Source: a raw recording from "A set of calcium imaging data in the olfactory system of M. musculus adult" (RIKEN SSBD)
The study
Two-photon GCaMP imaging at several levels of the adult mouse olfactory system, comparing activity during nasal airflow and during odors at several dilutions.

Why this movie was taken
It is the blank (no odor, inferred from the file name) trial of a concentration series that also has acetophenone- and guaiacol-mixture trials. The living mouse is tracheotomized, with artificial sniffing at one cycle per 0.6 s (inferred). GCaMP3 (brighter when calcium rises) reports mitral/tufted cells in the olfactory bulb, probably dendrites in glomeruli (inferred). Both panels show the same 509 x 24 µm strip. Top, gray: fluorescence, fixed contrast, lightly smoothed. Bottom: dF/F against the mean of 48-53 s, 4 µm blur; black no change, red +30%, yellow +80%, white +150% or more, blue -25%, cyan -50%. The 207 frames are 0.106 s apart, each the mean of 3 scans, covering 48.0-69.8 s of a 73 s recording. Stimulus and sniff times are not recorded; odor onset in the other trials is inferred at about 55 s. Motion and bleaching are uncorrected and detector offset is not subtracted. Nobody chose this recording for what it shows; it may be uneventful.

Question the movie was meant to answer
Does fluorescence along the strip change over time during artificial sniffing without odor, and if so where and when?

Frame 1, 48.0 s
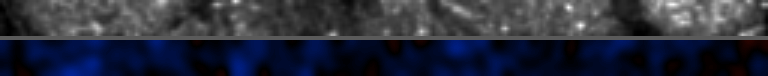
The strip probably crosses several glomeruli of the olfactory bulb, the neuropil balls where axons of sensory neurons sharing one odorant receptor excite the apical dendritic tufts of mitral and tufted cells. GCaMP3 in those cells brightens as calcium enters during depolarization and spiking. The resting signal is patchy: granular, brighter territories that fit dendritic tufts are separated by dark gaps, the clearest beside the brightest territory near one end, which could be glomerular borders or blood vessels. Small bright spots and a short oblique streak are probably dendrite segments.

Other work shows that many olfactory sensory neurons respond to airflow pressure as well as odorants, and that periglomerular and granule cell inhibition shapes the output. Artificial sniffing without odor therefore tests whether air alone paces these dendrites, here at about 0.6 s per cycle.

At this moment most of the strip sits modestly below its own 48–53 s mean, with only tiny patches slightly above it. Calcium is thus probably at a low point shared across territories, as expected between sniff-driven rises. A small focus shift could also dim everything together, and one frame cannot separate the two; recurrence at the sniff period would favor neural activity.

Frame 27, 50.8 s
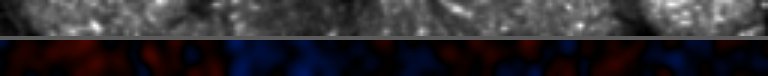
The dendrites in every territory now pulse together at about the artificial sniff rate. GCaMP3 crests near 48.2, 48.8, 49.4, 50.0 and 50.6 s, swinging from roughly 5% below the mean to 5–10% above it. Air alone therefore probably paces these mitral and tufted tufts; in other work sensory neurons and bulb output lock to sniffing without odor, partly through mechanosensation (PMC7378796).

The territories are not identical. At 49.0 s the territory opposite the brightest one is still raised while its darker neighbour is below its mean, with a fairly sharp edge between them. By 49.4 s nearly the whole strip is up, most in the brightest territory, and by 50.3 s it is low again. The darker territory shares the beat, but its average level wanders: lowest around 49 s, up at the 50.0 s crest, and down again by 50.8 s. The brightest territory tends to crest up to a tenth of a second early.

That contrast, with the fine structure holding its place, weakens the shared focus shift suggested earlier. Probably these are separate glomeruli with a common airflow rhythm but different tonic drive or inhibition. No lasting change in calcium is evident.

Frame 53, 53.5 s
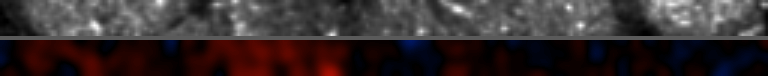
The darker glomerulus-like territory keeps the common sniff beat but changes its level from sniff to sniff, so its dendrites seem to break away from their neighbours. At 51.2 s GCaMP3 is up in both flanks while this territory is near its mean. At 51.8 s it responds most strongly, to nearly +20%, against about +5% on either side, and at 52.1 s it stays slightly high between flanks that are both low. By 53.1 s the contrast has reversed. Its edges hold throughout, which favors separate glomerular activity over a focus shift.

The flanks meanwhile crest every 0.6 s, near 51.2, 51.8, 52.4 and 53.0 s, so airflow pacing is firm. The darker territory's crests fall with theirs, so a delayed input is unlikely; more probably its tonic sensory input, local inhibition or excitability fluctuates over a second or so.

Its strongest rises, near 50.0 and 51.8 s and beginning again at 53.5 s, are about three sniffs apart, too few to call a slower rhythm. The new rise resembles the last one and marks no new state.

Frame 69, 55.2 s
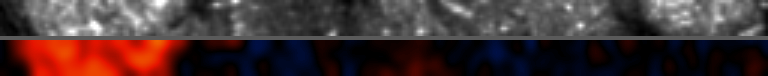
One glomerulus-like territory, at the end opposite the brightest one, has abruptly been recruited: calcium rises through nearly all its dendrites while the other territories stay near baseline. GCaMP3 there had kept its small sniff-paced swing at a slightly lower level, with lows near 54.0 and 54.6 s. From just below its mean at 55.1 s it jumps to about +30%, locally +40%, by 55.2 s. That far exceeds the earlier fluctuations. The rise stops near the dark gap bordering the darker neighbour, and the fine structure brightens in place, so a focus shift is unlikely.

Such a fast, bounded rise suggests a synchronous volley from one receptor's sensory axons, depolarizing the mitral and tufted tufts that share that glomerulus. It comes at the inferred odor onset, and in the odor trials of this same strip this territory also jumps between 55.1 and 55.5 s. Spontaneous activity is therefore unlikely. Probably the delivery system acts here even without odor, by changing airflow as a valve switches or by bringing trace odor. Whether the rise recurs with each sniff or fades will help separate these.

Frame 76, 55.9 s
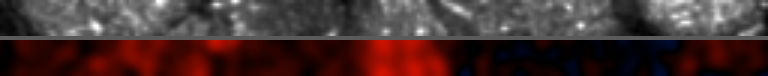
The recruited glomerulus-like territory gives a brief pulse, while a second territory near the strip's middle, beside the oblique streak, adds to the sniff rhythm it already had. In the first, GCaMP3 peaks at 55.3–55.4 s, averaging about +55% and reaching nearly +80% in places, halves by 55.6 s and is below +10% by 55.8–55.9 s. So steep a fall suggests that receptor drive ended quickly, perhaps helped by periglomerular inhibition.

The middle dendrites rise to about +25% at 55.4 s, fall to near their mean at 55.7 s and return to about +20% at 55.9 s. These crests keep the 0.6 s spacing seen since the start but stand well above the earlier ones, so each sniff now brings more receptor drive. The first glomerulus shows only a small shoulder at 55.9 s, so its large response was to a single sniff or puff, with adaptation or inhibition limiting repetition.

The brightest territory dips to about −9% at 55.6–55.7 s, then recovers. That is no deeper than its ordinary low between sniffs, so it is not evidence of lateral inhibition.

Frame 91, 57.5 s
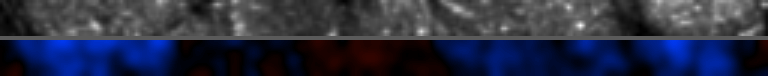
The middle glomerulus-like territory stays strongly driven at each sniff while the one that gave the large pulse sinks below its resting level. In the middle dendrites, GCaMP3 crests at 56.0, 56.7 and 57.2 s, each time near +22–25%, and falls to +2–10% between. Even spacing near 0.6 s and nearly constant size point to sniff-paced receptor input with little adaptation.

The darker neighbour, barely raised at the pulse, now joins with crests near +17% at 56.6 and 57.2 s, so its dendrites have probably gained receptor drive too; scattered fluorescence could add a little.

The formerly recruited territory is mostly below its mean from 56.4 s, reaching about −12% at 57.5 s, with patches near −20%. It is not silent, because small sniff-paced rises continue on the falling level. Less tonic sensory input or added inhibition could lower it. In other work, suppressed calcium in mitral and tufted cells nearly always came with less glutamate input (PMC8059884), which favors reduced drive. The brightest territory is also low at 57.5 s, but as the trough of its own cycle.

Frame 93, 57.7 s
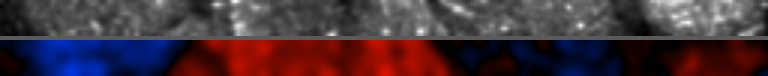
The middle glomerulus-like territory and its darker neighbour now raise calcium together at the next sniff, while the formerly recruited territory stays suppressed. Dendrites in both climb from near baseline at 57.5 s to about +17–19% within 0.2 s, almost equally, so scattered light from the middle does not explain the neighbour's rise. Both probably receive input in the same sniff phase, the one they have shared since the start; what has changed is how much each sniff adds.

The rise comes one sniff period after the crest at 57.2 s, so it continues the 0.6 s rhythm, and its similar size shows little adaptation.

The brightest territory moves from about −11% to +6%, rising slightly ahead of the middle, while the formerly recruited dendrites lift by only about 2% and remain near −10%, with a sharp border against their rising neighbour. A shared focus shift would not readily produce that split. Persistent inhibition or reduced receptor drive is more likely there.

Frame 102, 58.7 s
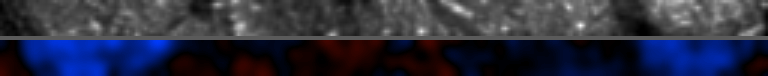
The middle glomerulus-like territory and its darker neighbour complete another joint calcium cycle, while the formerly recruited one stays suppressed. From the crest near 57.8 s, GCaMP3 in the pair falls to about +5% by 58.1–58.2 s, returns to about +20% at 58.4 s and is back near baseline by 58.7 s. The spacing of about 0.6 s matches the sniff period, so airflow-paced receptor input remains likely, and the second crest shows no sign of adaptation.

At 58.4 s the rest of the strip also lifts slightly, even the suppressed territory, which goes from about −16% to −8%. The rhythm is therefore common to all. Brain motion explains it poorly: the fine structure moves sideways by less than about 0.3 µm, mainly in a faster jitter near 2.7 per second that may be the mouse's own breathing. The brightest territory is already falling at 58.6 s while the middle is still raised, because it leads each cycle by about 60 ms.

The suppression has now lasted about 2 s. Reduced tonic input could hold it, as could slow inhibition; presynaptic GABA-B receptors are known to restrain sensory terminals (PMC10733964), though nothing here reports them.

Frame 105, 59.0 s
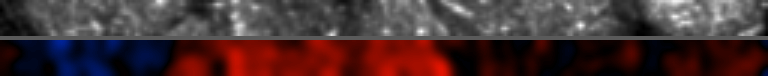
The middle glomerulus-like territory and its darker neighbour enter the next joint calcium cycle on schedule. GCaMP3 in the pair starts up at 58.8 s and reaches about +16–19% at 59.0 s, some 0.6 s after the last crest, further strengthening the case for airflow-paced receptor input onto these mitral and tufted dendrites.

The suppressed territory is still near its low when the pair begins to rise, then climbs from about −14% to −4%, and the brightest territory goes from about −11% to +5%. These lifts are probably the same sniff drive arriving on different baselines: in the suppressed glomerulus the sniff still gets through, but the tonic level stays down. Lasting recovery is not shown.

The fine structure moves by only a fraction of a micrometre across this rise, so lateral motion does not produce it. Dendrites just beyond the oblique streak barely change, leaving a sharp border that suggests separate glomerular input.

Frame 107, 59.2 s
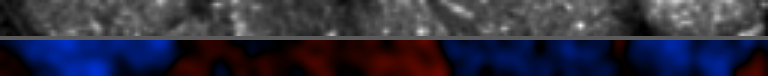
The middle glomerulus-like territory and its darker neighbour end this joint calcium cycle, and the other territories fall with them. GCaMP3 drops from about +19% to +7% in the middle and from +16% to +3% in the neighbour between 59.0 and 59.2 s. Probably the sniff-driven volley has ended and the mitral and tufted dendrites are clearing calcium.

The formerly recruited territory returns to about −10%, so its rise at 59.0 s was only a lift within the cycle, and its suppression continues. The brightest territory falls to about −8%, and dendrites beyond the oblique streak to about −6%.

So similar a fall everywhere fits the common sniff drive. It does not require motion: GCaMP3 decayed within about 0.2 s in beating heart cells (PMC4630588), and in the odor trials of this strip much larger signals fall by a third or more within one sniff. A small axial movement cannot be excluded. The pair stays above both flanks, with a sharp border at the streak, so its raised baseline probably reflects its own receptor input.

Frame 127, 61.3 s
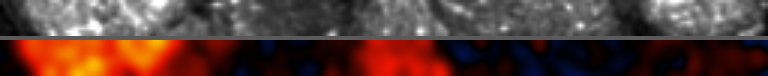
The glomerulus-like territory that pulsed at 55.3 s fires again, ending its long suppression. Its dendrites stay about 7–13% below their mean through 61.0 s, rising slightly at each sniff, then GCaMP3 jumps to about +27% at 61.2 s and +42% at 61.3 s, with patches near +60%, filling the territory and brightening its fine structure in place. Focus drift cannot explain this, because the brightest territory and the dendrites beyond the oblique streak stay near their means.

The synapses can still respond strongly, so adaptation was not a lasting block. The pulses are about 6 s, or ten sniffs, apart. In the odor trials of this strip the same territory also peaks again about 6 s after its first pulse, most clearly with weak guaiacol. Both pulses are therefore probably tied to the start and end of delivery, through pressure, airflow or trace odor, rather than to rebound or chance.

The middle territory keeps its rhythm, cresting at 59.6, 60.3, 60.8 and 61.3 s at about +17–23% and returning to near baseline between. Its darker neighbour joins at 60.2 and 60.8 s, near +12%, but stays near its mean at 61.3 s, so it has lost its extra drive one sniff earlier; the two probably receive separate input.

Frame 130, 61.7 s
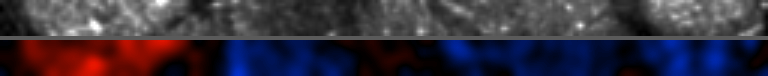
The re-activated glomerulus-like territory is ending its second pulse almost as quickly as its first, so its receptor input was probably another brief volley rather than sustained drive. GCaMP3 in its dendrites is still about +38% at 61.4 s, then falls to +26% at 61.5 s and +14% at 61.7 s. The middle territory declines in parallel, from +18% to baseline, which fits the end of another sniff-paced cycle.

The darker neighbour, the dendrites beyond the oblique streak and the brightest territory all sink to about −6 to −9%. Lateral inhibition spreading from the active glomerulus could contribute, but the ordinary troughs between sniffs are as deep without any such pulse, so common sniff timing is enough. Whether the re-activated territory now sinks below its mean again will test whether suppression follows each pulse.

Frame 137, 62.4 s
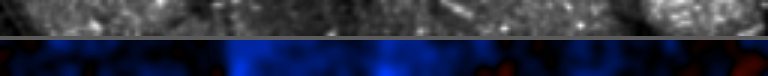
The middle glomerulus-like territory now loses its raised baseline, while the twice-pulsed one settles close to rest instead of returning at once to suppression. GCaMP3 lifts weakly along much of the strip at 61.9–62.0 s, one sniff after the last crest, but the middle dendrites reach only about +5%. They then fall to about −14% by 62.3 s and stay low at 62.4 s as the brightest territory, which leads the cycle, recovers to its mean. The darker neighbour stays below its mean throughout, near −11% at 62.4 s. The sniff rhythm itself continues, so what the pair has lost is extra receptor drive, or what it has gained is inhibition.

The pulsed territory lingers near +12% through the lift, then drops to about 5% below its mean. Suppression has not clearly followed this pulse yet.

The middle's raised drive was thus seen between the two pulses. This fits a change in airflow or trace odor that began near 55 s and ended near 61 s, the window in which odor drives this strip in the odor trials.

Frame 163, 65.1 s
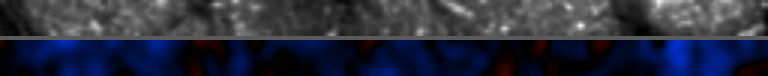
The mitral and tufted dendrites are back to the sniff rhythm alone, with no new pulse and none of the middle territory's earlier raised drive. The middle GCaMP3 signal crests near its mean at 62.6, 63.1, 63.8, 64.4 and 65.0 s and falls to about −12 to −16% between. Each swing is nearly as large as before 55 s, so airflow still paces these cells; extra receptor drive has gone.

The twice-pulsed territory cycles likewise, from near its mean to about −13% at 64.1 s. Its darker neighbour and the middle are low with it, so this is not the selective suppression that followed the first pulse. All three now average about 5–7% below their 48–53 s means, which slow bleaching, a small focus change or lower tonic activity could explain.

The dendrites beyond the oblique streak do not share that decline. They brighten to about +10% at 64.4 s, an unusually large crest for them, probably a stronger response to one sniff with some help from focus. The brightest territory seems to follow its own course, near its mean at 64.2 s while others are low and about −10% at 65.1 s as they crest, because it keeps its short lead in every cycle.

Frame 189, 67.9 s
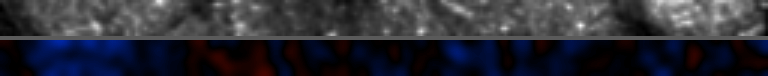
The sniff rhythm continues in every glomerulus-like territory, and none fires a pulse or regains the extra drive. At 65.6 s GCaMP3 rises to about +5% in the twice-pulsed territory and from the middle to beyond the oblique streak, while the darker territory only reaches its mean. It then sinks with the middle to about −8 to −11% at 66.5 s. At 67.4–67.5 s it crests near +4%, most strongly along its bright border, while its flanks reach only −1 to −4%; this has mostly faded by 67.9 s.

The darker territory rises and falls in the same sniff phase as its neighbours, but its level drifts over several sniffs, as before 54 s. Probably tonic input or local inhibition changes there. The edge at its bright border could also include slight motion.

The rise at 65.6 s shows that the twice-pulsed territory is not held in lasting suppression. Most crests nevertheless stay at or below the 48–53 s mean in the twice-pulsed, darker and middle territories, so some bleaching or focus drift remains possible.

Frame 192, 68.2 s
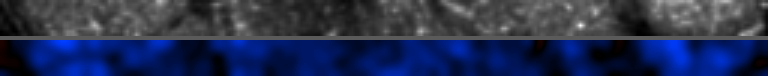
All the glomerulus-like territories now fall together into the low between two sniffs. The darker one's small remaining rise is gone by 68.0 s. GCaMP3 then sinks along almost the whole strip through 68.1 s, averaging about −7 to −13% at 68.2 s, with patches near −20% in the brightest and the twice-pulsed territories.

Receptor input probably pauses here while mitral and tufted cells clear calcium. The preceding crest was weak, so this low is deeper than most, but it comes on schedule, and a fall of this speed is within what GCaMP3 showed in other cells (PMC4630588). Slight axial motion could deepen it, although the fine structure stays in place laterally. Because both ends of the strip fall with the middle, nothing here points to inhibition selective to one glomerulus.

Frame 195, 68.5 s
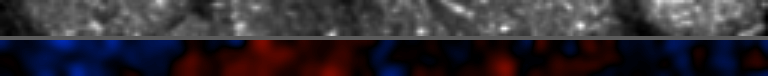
The whole strip climbs out of the shared low with the next sniff, and the darker glomerulus-like territory stands out because it starts from a higher level. At 68.3 s GCaMP3 is about −13% in the middle and in the twice-pulsed territory but only −6% in the darker one. By 68.5 s the middle has risen to about −1%, the twice-pulsed territory to −5% and the darker one to +7%. The gains, 9 to 13%, are alike, so all three are receiving the sniff in the same phase.

The darker territory's mitral and tufted dendrites probably have a little more tonic input or less inhibition at this moment, as at 51.8 s, but more weakly. The brightest territory returns only close to its mean. Dendrites beyond the oblique streak also recover, to just above their mean with a small bright spot leading, where returning focus may contribute. The swing matches baseline fluctuations, with no new pulse.

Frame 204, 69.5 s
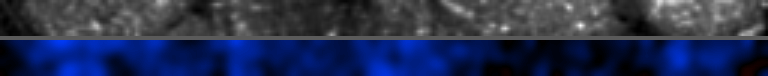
The mitral and tufted dendrites pass through two more sniff lows, separated by a lift that the darker glomerulus-like territory joins only weakly. That territory loses its rise by 68.7 s, and at 68.8–68.9 s GCaMP3 is about 8–12% below its mean in most territories, lowest in the twice-pulsed and brightest ones. At 69.1–69.2 s, from about the middle to the brightest territory, it reaches +2 to +5%, a gain of about 12% in the middle, while the darker territory gains only about 4% and stays below its mean. By 69.4–69.5 s most of the strip is low again, about −10 to −14%.

The lift follows the last one by about 0.6 s, on the sniff beat. The darker territory was the highest then and is among the lowest now, so its response to each sniff varies in size while its timing stays fixed. Bright spots sharpen at 69.2 s and dim by 69.4 s, so axial motion may add to this swing, but the regular spacing points mainly to sniff-paced input. No pulse or raised drive returns.

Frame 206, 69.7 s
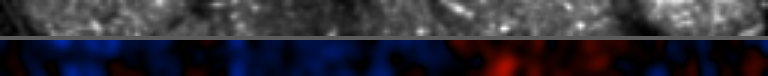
The next sniff lifts the strip again, and the dendrites beyond the oblique streak stand highest because they began least depressed. GCaMP3 there goes from about −4% at 69.5 s to +5% by 69.7 s. The brightest territory recovers from −10% to near its mean, the twice-pulsed one from −12% to −4%, and the middle from −14% to −4%; the darker territory gains less, from −10% to −5%. All are rising together about 0.5 s after the lift at 69.2 s, as expected if airflow still paces them.

The strongest rise beyond the streak, about +14%, sits on a small bright spot, and the streak sharpens too, so returning focus probably supplies part of it. That side has stayed near its 48–53 s level since 62 s while the territories between it and the far end have settled about 5% lower, which probably reflects lower tonic activity, slow bleaching or a slight change of focal plane.

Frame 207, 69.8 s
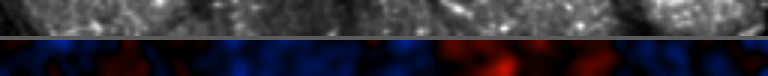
The mitral and tufted dendrites near the crest of this sniff in the same weak, uneven state, with no territory recruited in this last tenth of a second. Those beyond the oblique streak hold about +6%, still strongest on the small bright spot, while the middle and darker glomerulus-like territories remain about 4–6% below their mean GCaMP3 signal. The twice-pulsed territory climbs from about −4% to near its mean, slightly above it in one patch, as the brightest, which leads the cycle, slips a little lower. Both changes fit the ordinary beat, so neither shows new input or inhibition.

The persistent split between the streak's two sides probably reflects separate glomerular input, though residual focus change may still help the bright spot. Baseline-like sniff pacing is shown only up to 69.8 s, because the recording runs to 73 s.

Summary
Sensory axons carrying one odorant receptor converge on a glomerulus and excite its mitral and tufted dendrites, while local inhibition shapes the response. GCaMP3 reports the resulting calcium. The territories here are probably separate glomeruli, though their identity is inferred.

From 48.0 to 69.8 s every territory cycled with a period of 0.60 s, the artificial sniff rate, about 36 times. At rest most territories swung by 8–14% of their fluorescence. The brightest territory led the middle by about 60 ms; the darker one kept the middle's phase but drifted in level. At 55.2–55.4 s the territory opposite the brightest one pulsed to about +55% (locally +80%), then fell within half a second. From about 57.4 to 61.0 s it averaged about 10% below its mean and swung less, while the middle crested at +17–25% on each sniff, its darker neighbour joining from 56.6 to 60.8 s. The first territory pulsed again at 61.3–61.4 s, to about +40% (locally +60%). Afterwards the raised drive ended, and the plain sniff rhythm continued to 69.8 s. A change in airflow or trace odor during delivery between the pulses is the likeliest explanation.

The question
Yes, fluorescence changes without intended odor, in two ways. First, the whole strip is paced at 0.60 s, before, during and after the delivery window. Second, one end territory pulses at 55.2–55.4 and 61.3–61.4 s, and the middle is raised between. The 61.3 s frame is the best evidence for bounded activity: two territories brighten in place while others stay near their means.

Sniff-driven input explains the rhythm better than motion. Lateral movement stays under 0.3 µm and is mostly faster, near 2.7 per second; territories differ slightly in timing; and the swing grew in the middle (14% to 17%) while it shrank in the suppressed territory (12% to 7%). Sniff times are not recorded and axial motion cannot be measured, so the link to airflow remains an inference. In other work artificial inhalation of clean air excited only a minority of tufted cells (PMC6597857). The lower level of several territories after 62 s, about 5%, may include bleaching or focus drift.

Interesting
1. Two pulses ten sniffs apart in one territory. In four odor trials of the same strip this territory also jumps on one sniff at 55.1–55.7 s, dips, and peaks again 6.0–6.2 s after its first peak. The pulses are therefore very probably tied to delivery, even in a blank. Pressure or airflow is somewhat likelier than trace odor, because the first jump appears with either mixture while the darker territory, among the earliest and strongest responders to odor, barely responds here. Log valve, pressure and odor concentration over repeated blanks, with a clean or disconnected odor line.

2. Suppression between the pulses but not clearly after the second, with the sniff response reduced but not lost. Confidence is moderate for the suppression and low for its mechanism. Other work found that suppressed calcium in these cells nearly always accompanied reduced glutamate input (PMC8059884), which favors less sensory drive over lateral inhibition. Image glutamate or sensory axon calcium alongside mitral/tufted cells, and block GABA receptors locally.

3. Fixed timing with variable gain. The brightest territory's lead recurs before, during and after the delivery window, and the darker territory changes level, sometimes strongly (51.8, 53.6 s), without changing phase. Confidence is high for the rhythm and moderate for the lead. Record sniff phase, vary its rate, stop the pump, and correct motion with a calcium-insensitive marker.

